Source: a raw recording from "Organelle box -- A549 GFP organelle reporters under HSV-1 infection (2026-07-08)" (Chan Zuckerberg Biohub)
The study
Live human lung adenocarcinoma A549 cells, each well carrying one GFP-tagged organelle marker, are left uninfected or given mCherry-tagged herpes simplex virus 1 (HSV-1) at MOI 3 and imaged on a spinning-disk confocal. For this marker the archive has 32 infected fields (wells B1, C1) and 18 uninfected control fields (wells A1, D1).

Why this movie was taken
It is one infected field from a collection made to follow several organelles with and without virus; it was not chosen for what it shows. Four panels show the same field: top left, GFP-SEC61B (endoplasmic reticulum), maximum projection that may not span the whole cell depth; top right, label-free phase, one plane; bottom left, the virus's mCherry, which marks infected cells, one plane; bottom right, Hoechst (DNA), one plane. Seven frames, at 0, 3, 6, 9, 12, 15 and 18 h after virus addition; 0.351 µm per pixel. Contrast is fixed, with gamma 0.7 for fluorescence; bright parts can saturate. Bleaching, drift and focus are uncorrected. Cells can move, divide or detach unseen between frames.

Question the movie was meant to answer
Do the ER marker, cell shape, nuclear DNA stain and viral mCherry signal change over 18 h after virus addition, and if so when and in which cells?

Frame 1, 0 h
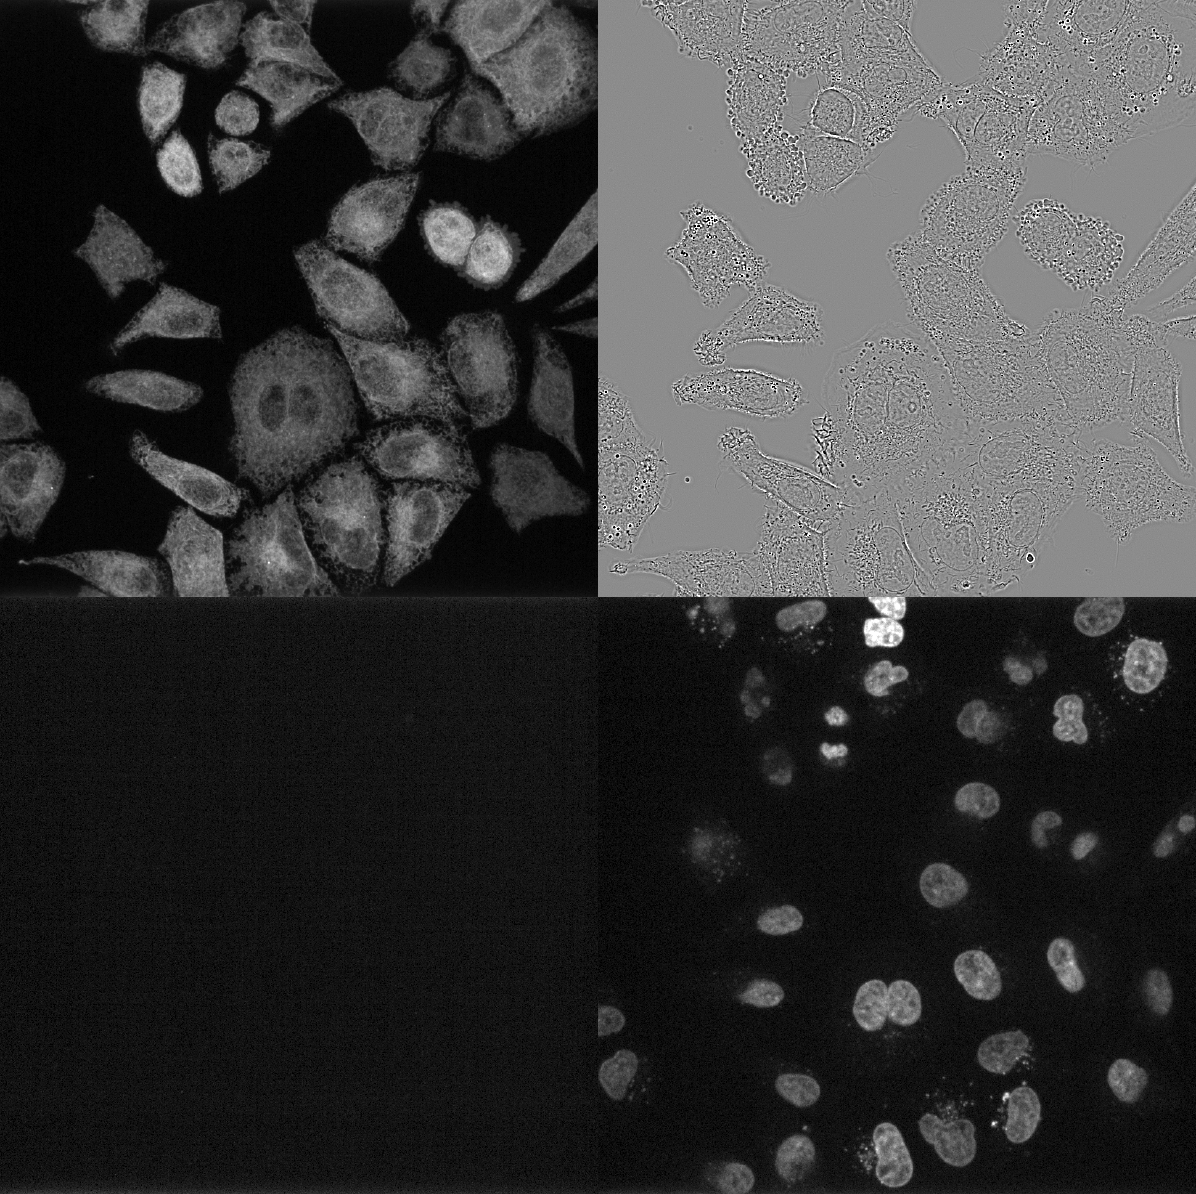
These A549 lung carcinoma cells are at the start of an HSV-1 challenge and do not yet show any infection. SEC61B is a subunit of the translocon, the channel through which new secretory and membrane proteins enter the ER, so its GFP tag outlines the ER and the nuclear envelope continuous with it. Here the ER is densest around the nucleus and thins into a lacy periphery, with expression differing between cells.

From other work, HSV-1 fuses with the cell, sends its capsid along microtubules to a nuclear pore, and replicates its DNA in the nucleus, while its glycoproteins are made in the ER. The experiment asks how ER, cell shape and chromatin change as this programme takes over. At MOI 3, random delivery would give about 95% of cells at least one infectious particle, but mCherry is at background everywhere: no detectable viral protein has accumulated, which does not exclude bound or entering virus.

Most cells are spread and attached, with textured interphase chromatin; one large cell is binucleate and several nuclei are lobed. Two small rounded neighbours with compact, bright DNA are probably finishing mitosis, so rounding alone will not prove infection. Hoechst specks around some nuclei, perhaps dye in lysosomes, also predate viral expression.

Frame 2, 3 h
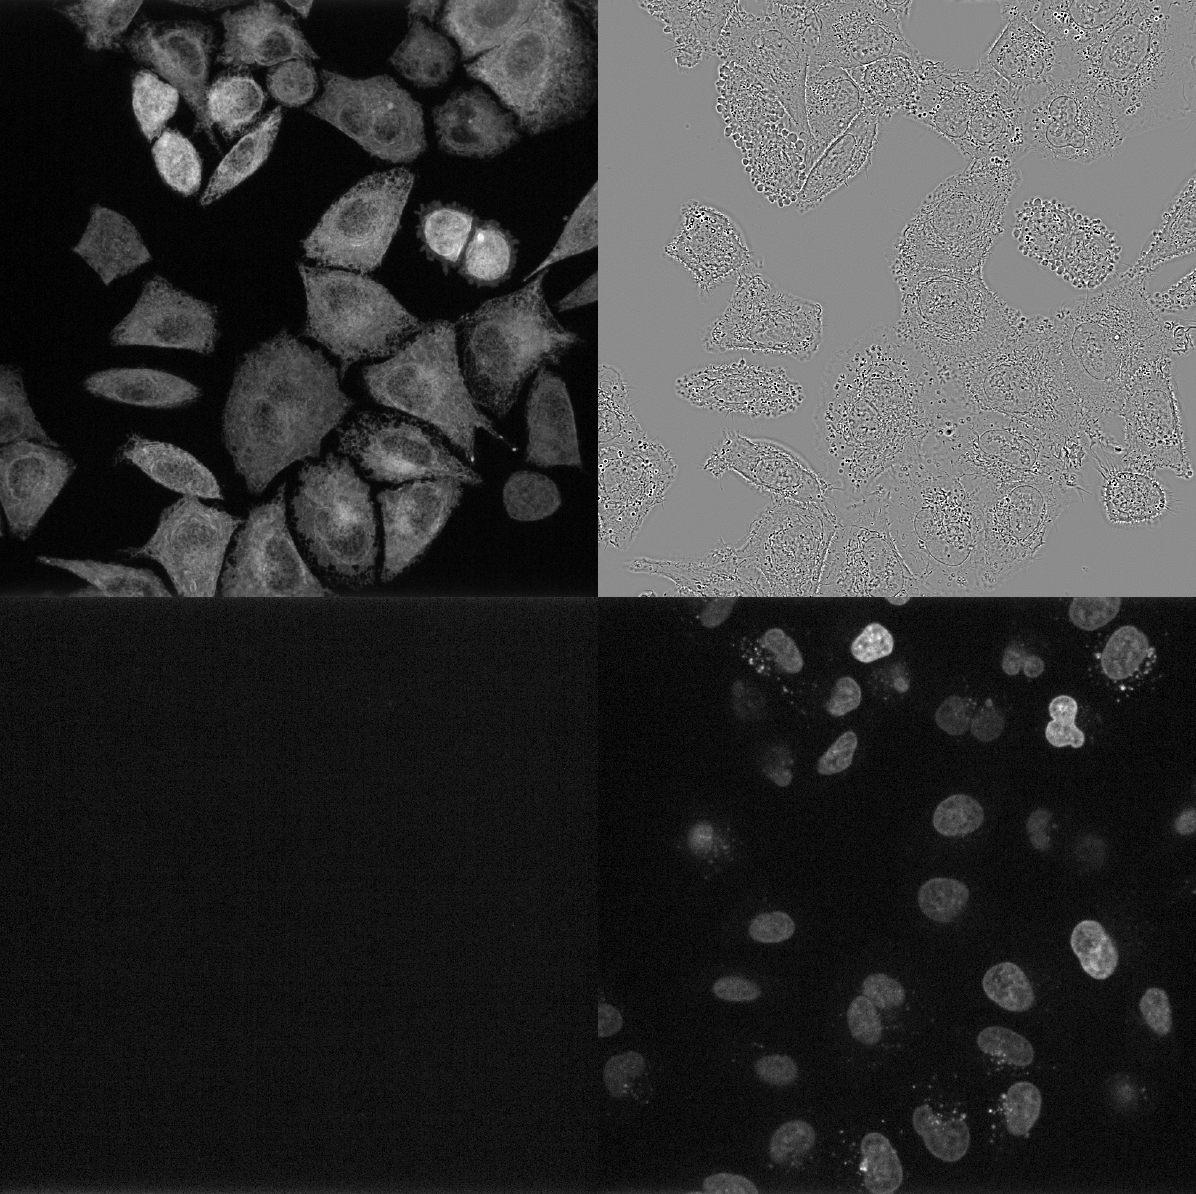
Infection is still silent at 3 h: mCherry stays at background in every cell. In other HSV-1 infections, capsids reach the nucleus and immediate-early genes switch on within these hours, so some cells are probably already in that phase. The lag before a visible reporter would include viral gene expression, mCherry maturation and accumulation above the detection limit.

What does change looks like ordinary cell life. The two small neighbours with compact DNA have spread, and their nuclei have enlarged into smooth ovals, supporting the earlier reading that they were daughters leaving mitosis. The binucleate cell's nuclei have swivelled around each other, and neighbouring cells have shifted and reshaped.

An angular cell at the lower right has rounded up, leaving thin retraction fibres. It could be entering mitosis or responding early to virus; its DNA is too far out of focus to tell. The SEC61B network otherwise remains perinuclear and lacy. Hoechst dims in many nuclei but not all, so bleaching or focus could explain it without chromatin change.

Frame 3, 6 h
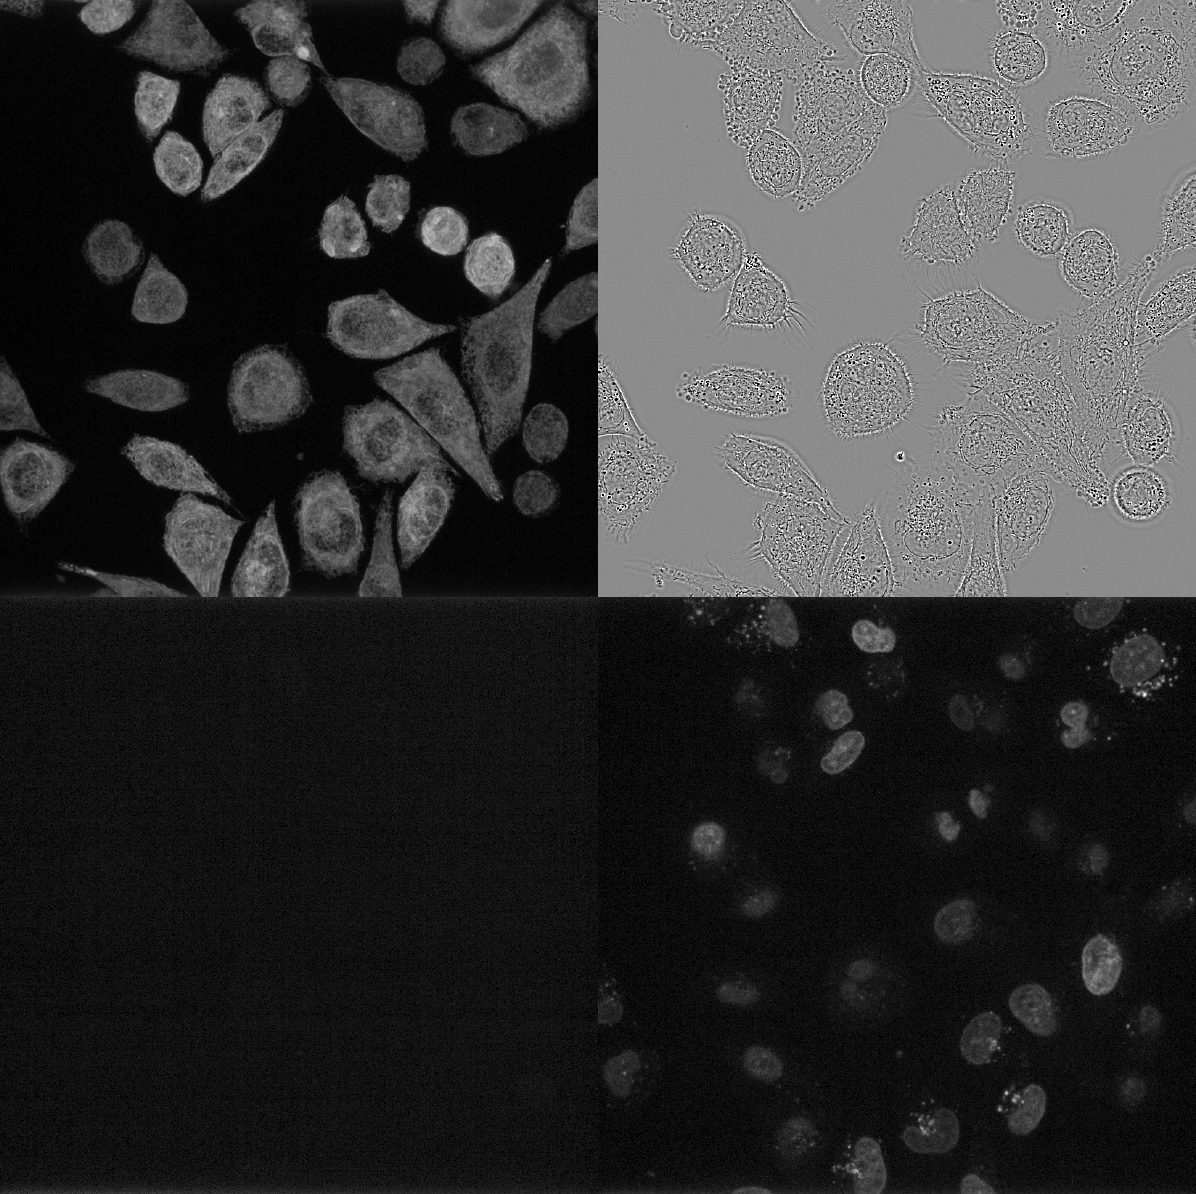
Many cells are now pulling in their edges, just as the first traces of viral expression appear. mCherry is barely above background in two rounded cells, one at the upper left and the lower-right cell that rounded by 3 h; elsewhere it is not clearly detectable. Rounding therefore came before reporter in the lower-right cell, which fits an early response to virus better than mitosis, usually about an hour.

The large binucleate cell has contracted from a broad sheet into a disc, its projected area falling from about 1,600 to 660 µm², and several neighbours have rounded or tapered, leaving fine retraction fibres. Area covered by ER-marked cells falls from about 49% of the field to 40%. It also falls over 3–6 h in two other infected fields but rises in three uninfected ones, so handling or light alone is unlikely and this is probably early cytopathic change.

One spread cell has been replaced by two small adjoining cells with small nuclei, probably daughters, so division continued somewhere in this interval. The bright pair has lost its scalloped, probably blebbing margin without dying.

SEC61B's lacy periphery draws in with the contracting cells, without clear ER fragmentation. Hoechst dims further and more than in controls, probably partly because rounding cells lift nuclei out of the plane.

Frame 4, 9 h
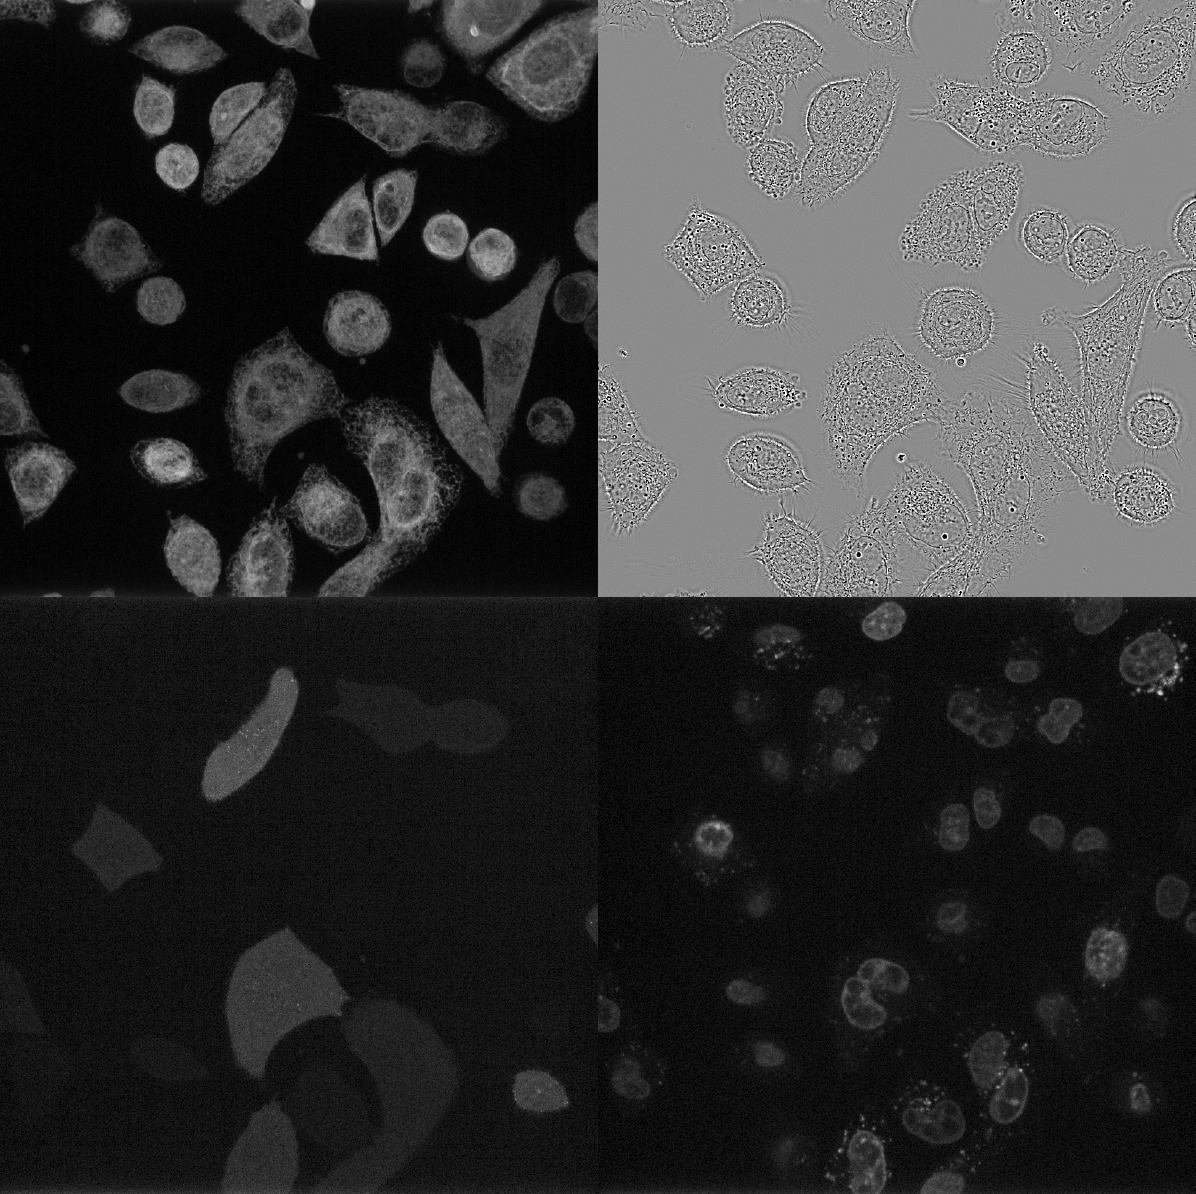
Viral gene expression has now become obvious: about ten cells show clear mCherry and several more a faint signal. It is diffuse across cytoplasm and nucleus, and its level varies widely, probably reflecting different starting times or genome doses; in another mCherry HSV-1 study at MOI 5, onset differed by more than 3 h between cells (PMC5671993).

The lower-right cell, first to round and among the first to show a trace of reporter, is now clearly positive. Shape is otherwise a poor guide: the mCherry-positive binucleate cell and a rounded cell near the left edge have spread again, while the bright round pair stays negative. Yet cell-covered area keeps falling, to about 36%, while uninfected fields fill in, so contraction still dominates.

Two sets of adjoining cells now share continuous outlines and matched mCherry. They may have fused, as HSV-1 glycoproteins can cause, but overlap is possible. The brightest, elongated cell now shows two nuclear profiles, and the mCherry-trace round cell beside it at 6 h is no longer separate, so it too may combine two cells.

The re-spread left cell's DNA forms a bright ring around a dark centre, and the binucleate and lower-right cells show rims, consistent with viral replication compartments displacing chromatin. SEC61B stays lacy in spread cells, but in a round, mCherry-dark cell above the upper joined pair it has gathered into a compact patch against the nucleus.

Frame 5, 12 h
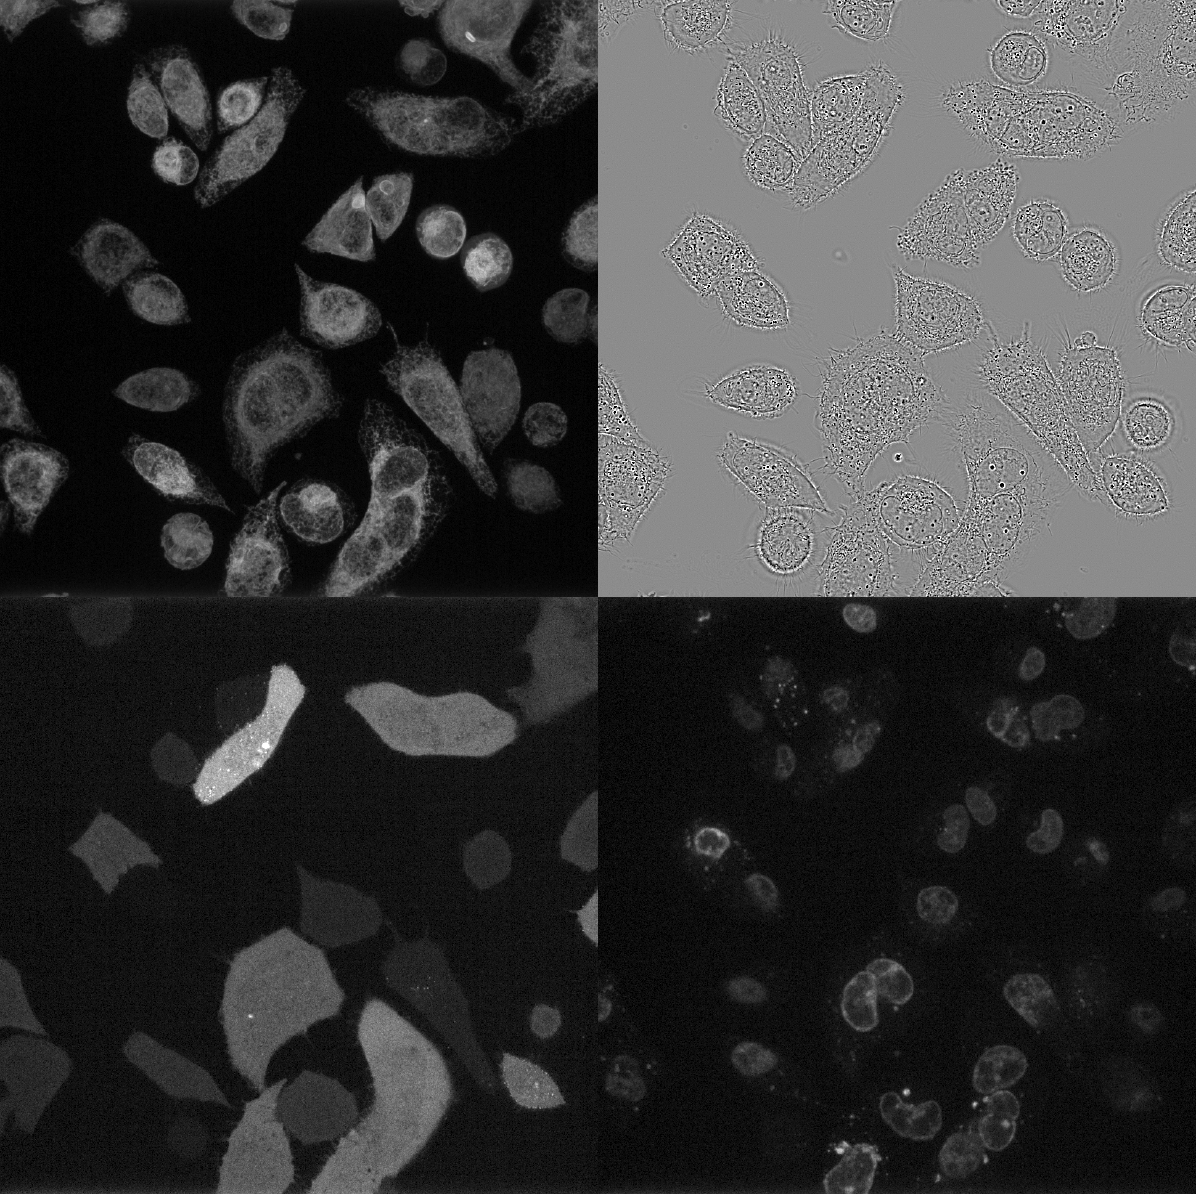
Viral expression is now spreading through the population and deepening within cells. About twenty cells show mCherry, roughly twice the number clearly positive at 9 h, and most earlier positives are brighter. One member of the persistent round pair has turned positive, confirming that some dark cells were lagging. The brightest cell has gained mCherry puncta, perhaps aggregates or vesicles.

Fusion is now more likely: the upper joined pair has lost its waist and shares uniform mCherry across one outline. It holds at least three nuclei, because one partner already had two at 3 h, and the long lower mass also holds three.

SEC61B reorganisation spreads from the single round cell at 9 h: compact patches now sit beside several nuclei. Two lie in the hollow of kidney-shaped nuclei, but both nuclei were already notched at 0 h, so the ER is probably filling a pre-existing hollow rather than making one. Patches also occur in mCherry-negative cells, possibly at an earlier stage. Dense ER beside a nucleus is seen in uninfected cells too, but there it grades into a spread lacy network.

Hoechst rims sharpen in the binucleate cell and its fused neighbour, consistent with chromatin margination. Rounding remains dissociated from mCherry: the central round cell re-spread as it became positive.

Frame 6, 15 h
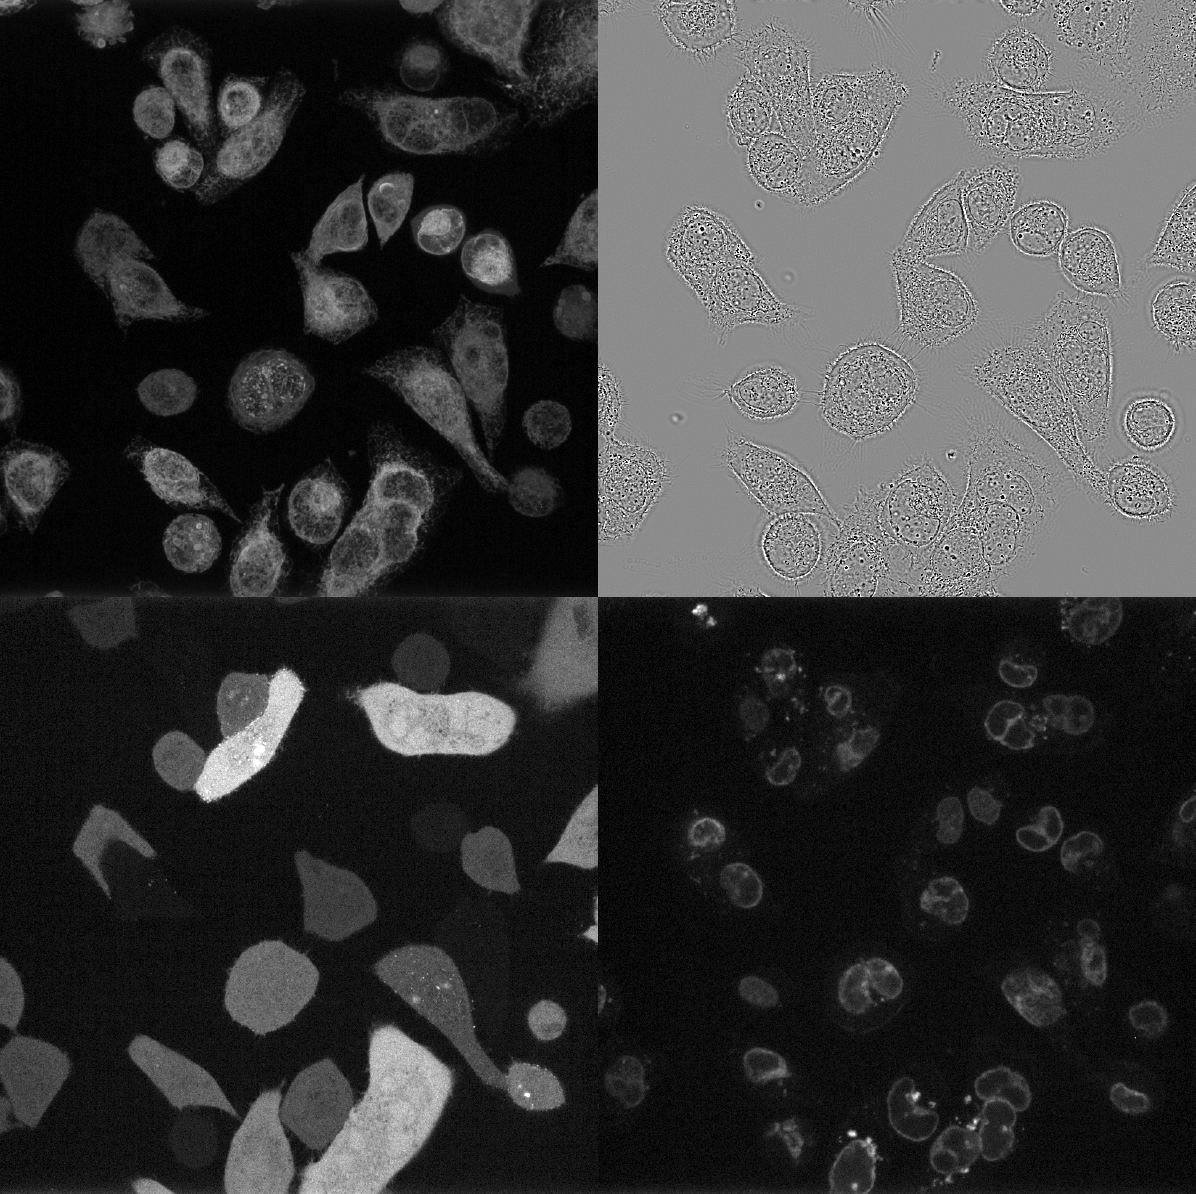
The infection is now in a more advanced phase of viral expression, and most cells in the field carry mCherry. The upper joined pair and the lower multinucleate mass have brightened together, to similar levels. The laggard of the round pair is now faintly positive. It already had a SEC61B patch at 12 h, so ER reorganisation can precede detectable reporter.

Chromatin changes are more widespread: about half the nuclei in focus, including both in the round pair, now show Hoechst rims around darker interiors, up from a handful at 12 h. Such rims are rare in uninfected fields. Expanding replication compartments would push host chromatin outward this way, as followed live in other HSV-1-infected cells (PMC6832731), though better focus may sharpen some rims.

The binucleate cell has rounded again while staying mCherry-positive, and SEC61B has condensed into bright dots around and between its nuclei. This could be ER compaction or protein aggregation; rounding alone would also crowd the projection.

At the left, two cells share one phase outline, yet mCherry stops sharply between them, bright in one and faint in the other. They have not freely mixed cytoplasm, so outline alone cannot prove fusion. The wide cell behind the elongated one in the lower centre has just become faintly positive.

